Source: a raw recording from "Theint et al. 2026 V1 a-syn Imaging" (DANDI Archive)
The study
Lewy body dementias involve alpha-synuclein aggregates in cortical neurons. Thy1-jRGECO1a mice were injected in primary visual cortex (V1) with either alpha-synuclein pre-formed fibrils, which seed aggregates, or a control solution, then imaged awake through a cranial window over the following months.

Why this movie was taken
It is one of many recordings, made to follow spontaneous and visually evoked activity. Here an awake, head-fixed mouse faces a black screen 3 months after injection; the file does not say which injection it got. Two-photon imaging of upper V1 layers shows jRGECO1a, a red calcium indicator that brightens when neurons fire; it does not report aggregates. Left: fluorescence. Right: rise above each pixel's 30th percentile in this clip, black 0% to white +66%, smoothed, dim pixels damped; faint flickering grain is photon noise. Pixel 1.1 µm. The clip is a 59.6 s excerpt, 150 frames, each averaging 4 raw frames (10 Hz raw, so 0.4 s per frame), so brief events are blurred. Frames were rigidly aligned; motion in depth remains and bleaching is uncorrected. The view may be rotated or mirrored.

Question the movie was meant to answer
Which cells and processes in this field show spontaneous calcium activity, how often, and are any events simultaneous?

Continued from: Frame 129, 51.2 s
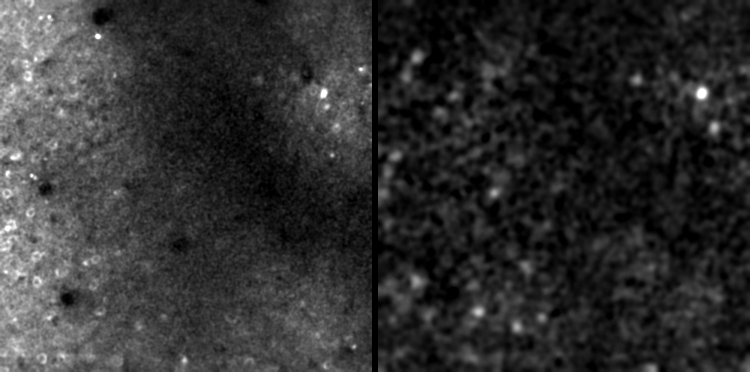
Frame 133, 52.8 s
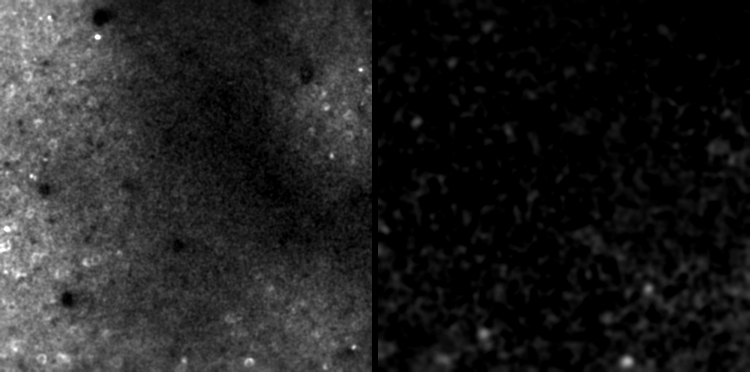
Neurons keep firing in turn, and the soma across the shadow that looked newly active at 51.2 s now shows its decay. It stays strong at 51.6 s, weakens in place at 52.0 s and is gone by 52.4 s, so it fired for at least two frames and then cleared. A soma near the lower vessel rises as it holds, peaking at 51.6 s and dimmer at 52.0 s, probably a smaller burst.

At 52.4 s three well-separated somata brighten together, in the upper labelled tissue, at the densely labelled margin and on the lower margin, while the neuropil falls. A general lift cannot explain that, but three cells in one frame is within chance, so coincident firing is as good a reading as shared input. The tissue texture between active cells also begins to drift back toward that seen before 30.4 s. A changing focal plane may therefore help to select them. By 52.8 s the lower-margin soma keeps a moderate signal, the upper one is faint and the third is lost, the usual falls after brief bursts.

The neuropil settles to about its baseline by 52.8 s, leaving the network quiet.

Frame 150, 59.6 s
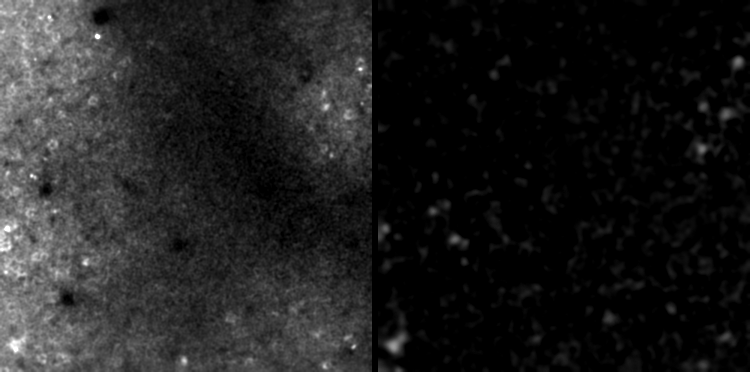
Neurons keep firing sparsely and mostly in turn. The lower-margin soma gives two separate bursts: it is back near baseline by 53.6 s, then strong at 54.0 s, weaker at 54.4 s and faint by 54.8 s. A neuron at the edge of the upper vessel does the same on a longer scale, up from 53.2 s with a peak at 54.4 s, then again at 56.8 to 57.2 s. A vessel's edge is where displacement could mimic firing, but the vessel does not shift, so repeated bouts of firing are likely. The tissue texture has drifted back to roughly its state before 30.4 s, so cells seen in between may now be out of view.

A soma at the densely labelled margin stays up at varying strength from 55.2 to 58.4 s, as repeated firing could produce, and a well-labelled neighbour overlaps with it. The strongest cells near the upper vessel differ between 57.2 and 58.4 s, while the neuropil is raised.

At 59.6 s a lower-corner soma and several somata across the shadow rise weakly against quiet neuropil, and the clip ends before any decay. This interval therefore adds staggered single-cell transients and no synchronous event.

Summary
Excitatory neurons in upper V1 fire on ongoing cortical and thalamic input even with a black screen. Spikes open voltage-gated calcium channels, jRGECO1a binds the calcium and brightens, and the signal falls as calcium is cleared. In V1 of anaesthetised Thy1-jRGECO1a lines it halves in about 110 to 180 ms (PMC6181368), so one burst fills only a frame or two here. The cells behave that way: strong transients rise within a frame and typically keep about a third of their height 0.4 s later. Signals that last longer mean continued firing, as in the upper-margin soma (8.4 to 9.2 s) or the one below the upper vessel (30.4 s onward, uneven). Single bursts include one beside the lower vessel (27.2 s) and one above it (47.2 s). Over the minute activity was mostly sparse and passed between neurons. Broad neuropil lifts of 10 to 15% at 30.4, 34.4, 40.0 and 47.2 s were brief and probably real, because compact static puncta did not rise consistently with them. The imaged plane did slip slightly at 30.4 s and drifted back by about 54 s, which brought some cells in and out of view but cannot explain lifts that end within a second.

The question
Which and how often: about 150 soma-sized sites, on both sides of the shadow, cross a strict threshold at least once, typically with two or three events in the minute, although the slip and the blur of 0.4 s frames make individual rates approximate. Several cells fire repeatedly: the well-labelled soma at 5.6, 6.4 and 44.8 s, and the lower-margin one at 20.0, 41.6, 52.4 and 54.0 s. Processes: a thin one linking two lower-corner profiles brightens with them; the one at 30.4 s stays uncertain. Simultaneous events: yes. More sites rise together at 28.8, 34.4 and 47.2 s (12 to 14) than independent firing would give, and the last two share eight sites where about one is expected. Separately, four distant sites rise together at 6.8, 17.2, 18.8 and 22.0 s in quiet neuropil. Co-rises at 13.6, 37.2, 50.8 and 52.4 s are within chance across the field.

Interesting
1. A small ensemble, consisting of the lower-corner pair, a well-labelled soma and a cell at the densely labelled margin, fires together four times in 15 s across more than 400 µm, when the neuropil is low. Confidence is high that they coincide, and low about why. The pair could be one cell. After 30.4 s the margin cell keeps firing while the others join weakly, perhaps because the plane slipped. Recording at several depths could show whether the group persists, and photostimulating one member would test connection.

2. Whole-field neuropil lifts recur, some with many somata, and troughs near 32 and 46 s precede the 34.4 and 47.2 s events. Shared input tied to movement or arousal is the likely cause, since the largest lift coincides with the slip of the plane. Confidence in a neural origin is moderate, and in arousal low. Running, whisking and pupil recordings, with a calcium-independent second fluorophore, would separate these.

3. Small puncta, such as one beside the upper vessel, stay bright throughout. They may be indicator trapped in lysosomes, as known for jRGECO1a (PMC4846379), or cut processes. Confidence is moderate that they are not active somata. A depth stack and LAMP1 staining would distinguish these; comparing injection groups could show whether they relate to pathology.

